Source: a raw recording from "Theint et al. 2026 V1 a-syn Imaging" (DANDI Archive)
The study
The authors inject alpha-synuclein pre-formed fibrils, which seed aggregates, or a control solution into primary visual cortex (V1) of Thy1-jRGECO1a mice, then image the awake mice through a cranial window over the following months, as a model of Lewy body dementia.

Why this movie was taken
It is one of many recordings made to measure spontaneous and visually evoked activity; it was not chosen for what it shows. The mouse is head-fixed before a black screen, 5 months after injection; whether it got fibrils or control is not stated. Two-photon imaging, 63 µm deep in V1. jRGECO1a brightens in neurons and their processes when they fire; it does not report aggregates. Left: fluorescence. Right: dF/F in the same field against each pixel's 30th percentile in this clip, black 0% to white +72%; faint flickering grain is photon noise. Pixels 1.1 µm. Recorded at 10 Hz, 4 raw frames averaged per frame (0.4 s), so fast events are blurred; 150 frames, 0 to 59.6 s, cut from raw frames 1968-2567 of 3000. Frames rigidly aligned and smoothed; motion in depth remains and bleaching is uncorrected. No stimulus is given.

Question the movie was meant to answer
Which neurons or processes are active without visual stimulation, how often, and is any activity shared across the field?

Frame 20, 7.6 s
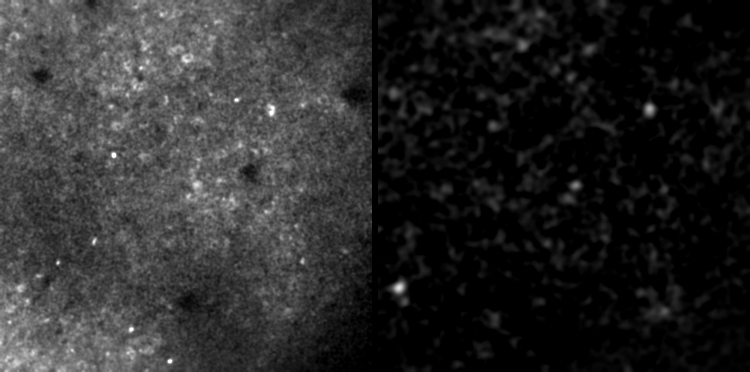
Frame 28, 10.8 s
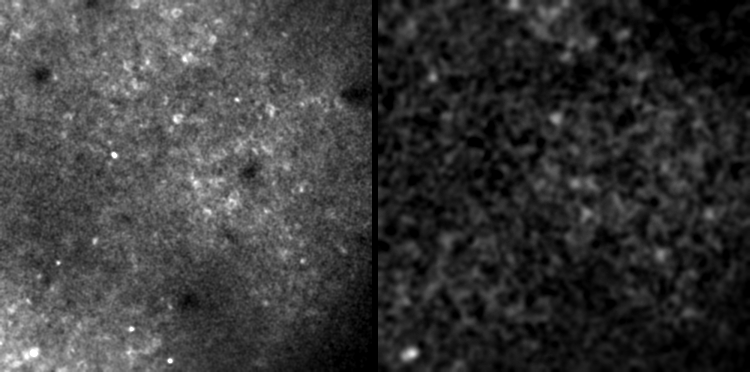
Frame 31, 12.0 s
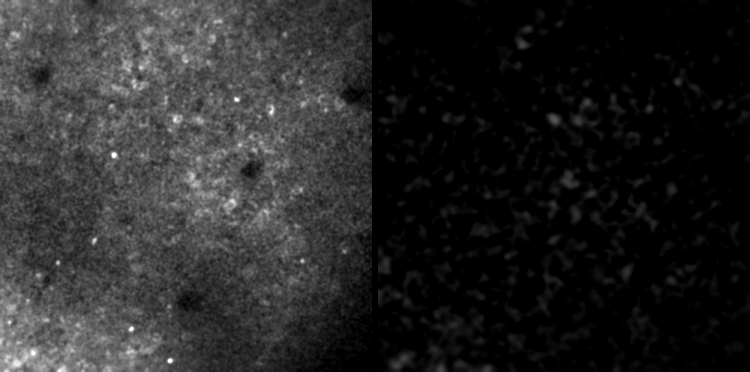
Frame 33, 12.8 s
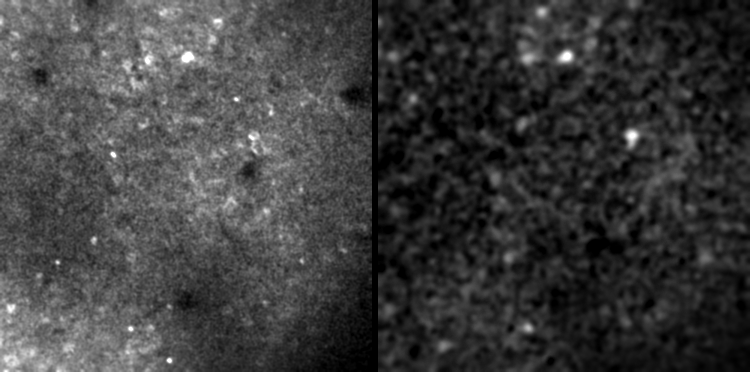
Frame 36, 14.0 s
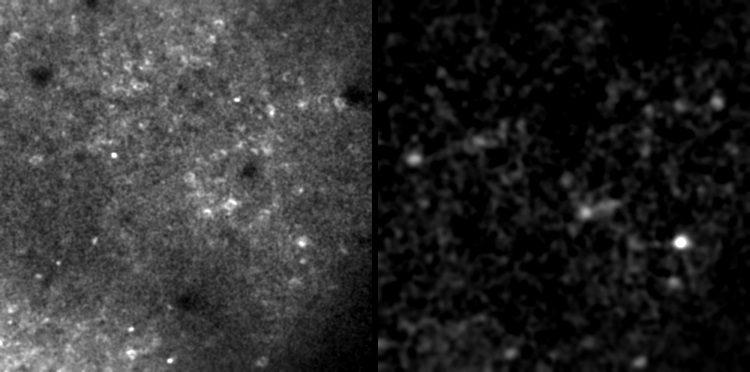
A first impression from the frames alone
Every clear movement falls next to a field-wide low in activity. The summary treats the silence after the 41.2 s movement as one case, but it looks like a pattern. Blur at 3.6 s is followed by a neuropil low at 4.0 s, blur at 16.4 s by a nearly empty field at 16.8 s, blur at 34.0 s by a lull at 34.4 s, and blur at 41.2 s by the deepest lull at 41.6-42.0 s. At 12.4 s the low comes just before the blur. In several of these lulls rings are sharp again, so lost focus does not fully explain the silence. Locomotion usually raises mouse V1 activity, so brief suppression around a movement would be unexpected. It could reflect a twitch, a blink or eye movement, or a change of state. Alternatives are a small depth offset that outlasts the blur, or chance, since other lulls (for example 22.0 and 50.0 s) have no reported movement. Five events are too few to decide.

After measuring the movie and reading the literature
Dimming after image jolts, not proven beyond chance
In one minute of recording from a mouse's visual cortex, four of five image jolts are followed within a second by a brief field-wide dimming and the fifth by a brightening; dimmings also come without jolts, other recordings do not repeat the link, and none from this mouse has a comparable jolt, so chance is the likeliest but not the only explanation.

First, what cannot be tested: only 600 of 3000 raw frames are available, with no z-stack or behaviour video, and the two other movies of this mouse have no comparable movement (at most 4% loss of texture contrast, against 19-23% here).

Background activity in this superficial V1 field brightens and dims as a whole, with a local dip about every 1.6 s. The question is whether small movements are followed by a dip more often than expected.

The movements are real: at all five times static texture blurs and specks lose 16-25% of their contrast. After four of five (3.6, 16.4, 34.0, 41.2 s), fluorescence reaches a low of -3 to -7% within 0.8 s over nearly all the field, and bright spots become scarce. After 12.4 s it rises 11%. 'Every' therefore holds only if a dip before the blur is counted, and a low lies within -1 to +2 frames of 52% of random times. The deepest low of the clip, 1.2 s, has no blur, and 7 of 11 deep lows follow none.

Some tests go against a chance reading. A contrast rule that finds the same five events gives nominal p=0.02-0.05, the strict after-blur test 0.004, and the three strongest blurs 0.013. Other rule-based lists give 0.05-0.33, and removing a single contributing event from the six-event list gives 0.13-0.23.

In five other movies, lows follow 3 of 26 movement events, with 4.3 expected. A 3% dip after 80% of events would be detected with 88% power, but after half only 52%. The four events elsewhere with clear contrast loss, none in this mouse, precede a rise (+4.2% against +1.8%). Depth also differs, so an effect confined to this mouse or to superficial cortex is not excluded.

A lasting depth offset is unlikely at 34.4-42.0 s, where specks have recovered, but possible at 4.0 and 16.8 s; axial shifts are a known confound (PMC7318612). A state change is possible but unmeasured. The nearest paper opened, PMC5883328, reports depolarization then hyperpolarization in V1 with arousal; only a fall without a rise would be new. V1 excitatory cells were largely unresponsive to running in darkness (PMC5030095).

Seen: four of five blurs precede a field-wide low in one clip. Inferred: chance plus selection is likeliest (about 50%). The cause is undecided and movement suppression is not established. The source paper could not be read.

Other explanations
1. Brain-state change with a twitch, known kind (about 22%). For: field-wide lows with fewer bright spots; texture recovered by 34.4 s (correlation 0.81, specks 1.08). Against: +11% after 12.4 s; no repeat. Untested: no pupil, face or running signal with the clip.
2. Residual axial offset or blur dilution (about 20%). For: axial shifts change intensity (PMC7318612); the 3.6 s low begins in the blur frame; specks are still 0.95 at 4.0 and 0.93 at 16.8 s. Against: specks are 1.08 at 34.4, 1.00 at 41.6 and 0.99 at 42.0 s, when lows are deep; post-blur lows share no spatial pattern (mean correlation 0.06, with other lows 0.02). No z-stack, so not corrected.
3. Blink, eye movement or a movement-specific suppression (about 8%). Nothing in the clip measures it.

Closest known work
Nearest: PMC5883328 (opened, passages): widefield voltage imaging; in mouse V1 arousal/running caused depolarization then hyperpolarization. Same: V1, a fall following movement. Differs: voltage, running bouts, a rise first, measured behaviour. Left as new, if real: a fall within 0.4-0.8 s without a prior movement-linked rise, in superficial V1 calcium signal; not established here.
PMC5030095 (opened): in darkness V1 excitatory neurons were largely non-responsive to locomotion; no field-wide dip in the passages read.
PMC7318612 (opened): behaviour-linked z shifts change fluorescence in mouse V1.
PMC13326863 (opened): spontaneous whisking occurs with whole-body twitches and pupil dilation; auditory-cortex neurons excited or suppressed.
PMC10089924 (opened): in mouse visual cortex arousal-associated neuronal activity rises with movement, then diminishes.
PMC5519560 (abstract only): neuropil fluctuations are coherent across V1.

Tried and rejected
Strip-by-strip shift finds no event above z=2.5 in the main movie although blurs are visible, so its nulls alone do not count; correlation, contrast and a combined score were also used, and the contrast and combined scores recover all five. Two runs failed and were redone as a check. Dark vessel pixels dip 2-6% in both blur and blur-free lows, not discriminating. Lows show no common spatial pattern. Lag correlation of movement with fluorescence is -0.23 at +0.4 s here and -0.06 to +0.19 elsewhere. My first power test assumed a dip after every event; a check repeats it with partial penetrance and shows weak same-mouse power. Many windows and lists were tried; all p values are nominal.
Processing: averaging 4 frames and rigid alignment can dilute bright objects within a blur frame and hide sub-0.4 s order; they should not by themselves cause lows in later frames. The 60 s excerpt leaves only five events and makes chance alignment and event choice the main danger.

